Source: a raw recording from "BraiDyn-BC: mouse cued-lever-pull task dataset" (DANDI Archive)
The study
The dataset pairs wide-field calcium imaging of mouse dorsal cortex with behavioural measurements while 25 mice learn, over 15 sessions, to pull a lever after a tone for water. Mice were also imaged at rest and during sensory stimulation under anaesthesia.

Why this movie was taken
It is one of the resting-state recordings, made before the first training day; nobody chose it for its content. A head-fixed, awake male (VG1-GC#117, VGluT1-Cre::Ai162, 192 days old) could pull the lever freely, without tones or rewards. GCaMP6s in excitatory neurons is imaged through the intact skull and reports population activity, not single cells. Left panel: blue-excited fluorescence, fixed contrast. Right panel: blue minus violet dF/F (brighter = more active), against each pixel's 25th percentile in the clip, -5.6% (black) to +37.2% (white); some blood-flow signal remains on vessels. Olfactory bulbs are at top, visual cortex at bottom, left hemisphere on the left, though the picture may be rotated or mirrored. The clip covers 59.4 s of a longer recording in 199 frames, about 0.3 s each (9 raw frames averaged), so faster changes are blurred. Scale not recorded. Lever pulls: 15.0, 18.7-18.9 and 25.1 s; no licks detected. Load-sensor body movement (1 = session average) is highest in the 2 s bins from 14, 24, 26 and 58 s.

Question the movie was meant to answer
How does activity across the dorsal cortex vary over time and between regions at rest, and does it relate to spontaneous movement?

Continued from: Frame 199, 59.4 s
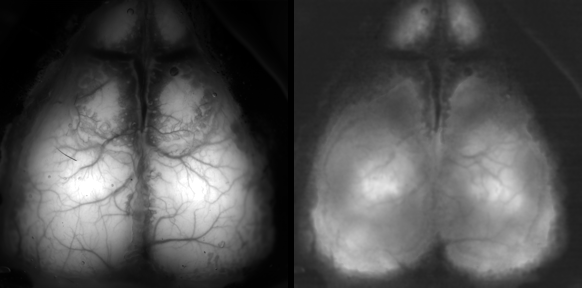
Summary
Excitatory neurons across dorsal cortex are coupled through thalamic loops, long-range axons and the callosum, and GCaMP6s reports their pooled calcium. Over this minute the cortex alternated between low states (8.4, 17.7, 46.8 s) and a few recurring, mostly bilateral patterns. A frontal-motor and lateral pattern, probably including face and whisker areas, appeared at 7.5, 20.1, 31.5, 42.3 and 54.6 s. Near-cortex-wide surges with paired central foci, probably hindlimb-trunk somatosensory cortex, arose at 3.9-4.5, 25.2, 33.9, 44.7 and 48.0 s. After several surges the front emptied first, leaving visual or posterolateral cortex active (34.8, 45.6 s); by 48.6 s visual cortex strongly brightened. Visual cortex also fired alone, right at 35.4 s and strongly left at 36.3 s, and led at 56.7 s. Central activity was prolonged around the 15.0 s pull, after the 25.1 s pull and from 56.7 to 59.4 s. Shared thalamic or neuromodulatory drive probably synchronises the hemispheres. Blood volume probably deepens the dips; residual tissue shift is too small to make the surges.

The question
The movie answers this partly. Variation over time and between regions is clear: activity is visual at 0.0 s, posterior at 34.8 s, and central plus visual at 59.4 s, with a frontal low at 17.7 s. The hemispheres usually match, but visual cortex can be one-sided (36.3, 44.1 s).

The link to movement depends on region. Averaged in the 2 s bins, central cortex follows body movement best (correlation about 0.74), with posterolateral, visual and lateral cortex at 0.6-0.7 and frontal-motor cortex only 0.35; a few large bins dominate these values. All three pulls fell within broad or central activation, and sustained central activity overlapped high-movement bins (14.1-15.3, 25.2-26.4, 58-59.4 s). Yet surges at 7.5, 33.9, 42.3 and 44.7 s occurred without pulls in quiet bins; the one at 48.0 s opened a bin slightly above average. Three pulls, 2 s bins and unmeasured facial movement prevent firm conclusions about cause or order.

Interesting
1. Paired hindlimb-trunk foci recur with forelimb pulls and without them, and the left one precedes the 15.0 s pull (14.1 s). Around the 18.7-18.9 s pull the left focus lies further forward, probably nearer forelimb cortex. Whole-body bracing could drive the pairs. Recurrence is clear; area identity and cause are moderately uncertain. Test with sensory mapping, paw-force sensors and video.

2. The olfactory bulbs often peak as cortex falls (8.4, 21.0, 46.2 s), yet they are not independent: their signal follows central cortex with a delay of about 0.6 s (correlation 0.8) and rises in high-movement bins. Movement or arousal could recruit cortex first and then sniffing, which drives mitral and tufted cells; slower bulb dynamics are an alternative. The delay is fairly certain within this clip, its cause is not. Test by recording respiration and pupil and blocking the nostrils.

3. Frontal-lateral surges collapse within about a second and often leave a dip below baseline 1.2-2.1 s after the peak, while posterior cortex stays active. Inhibition or withdrawn drive could end them, with blood volume deepening the dip. Brief, symmetric anterolateral flashes also resemble epileptiform events in some GCaMP6 lines (PMC5604087); this line was not among those tabulated there, and nothing here decides it. The order is well supported, but the mechanism is not. Test with faster unaveraged imaging, a calcium-insensitive fluorophore, and electrophysiology in frontal and visual cortex.

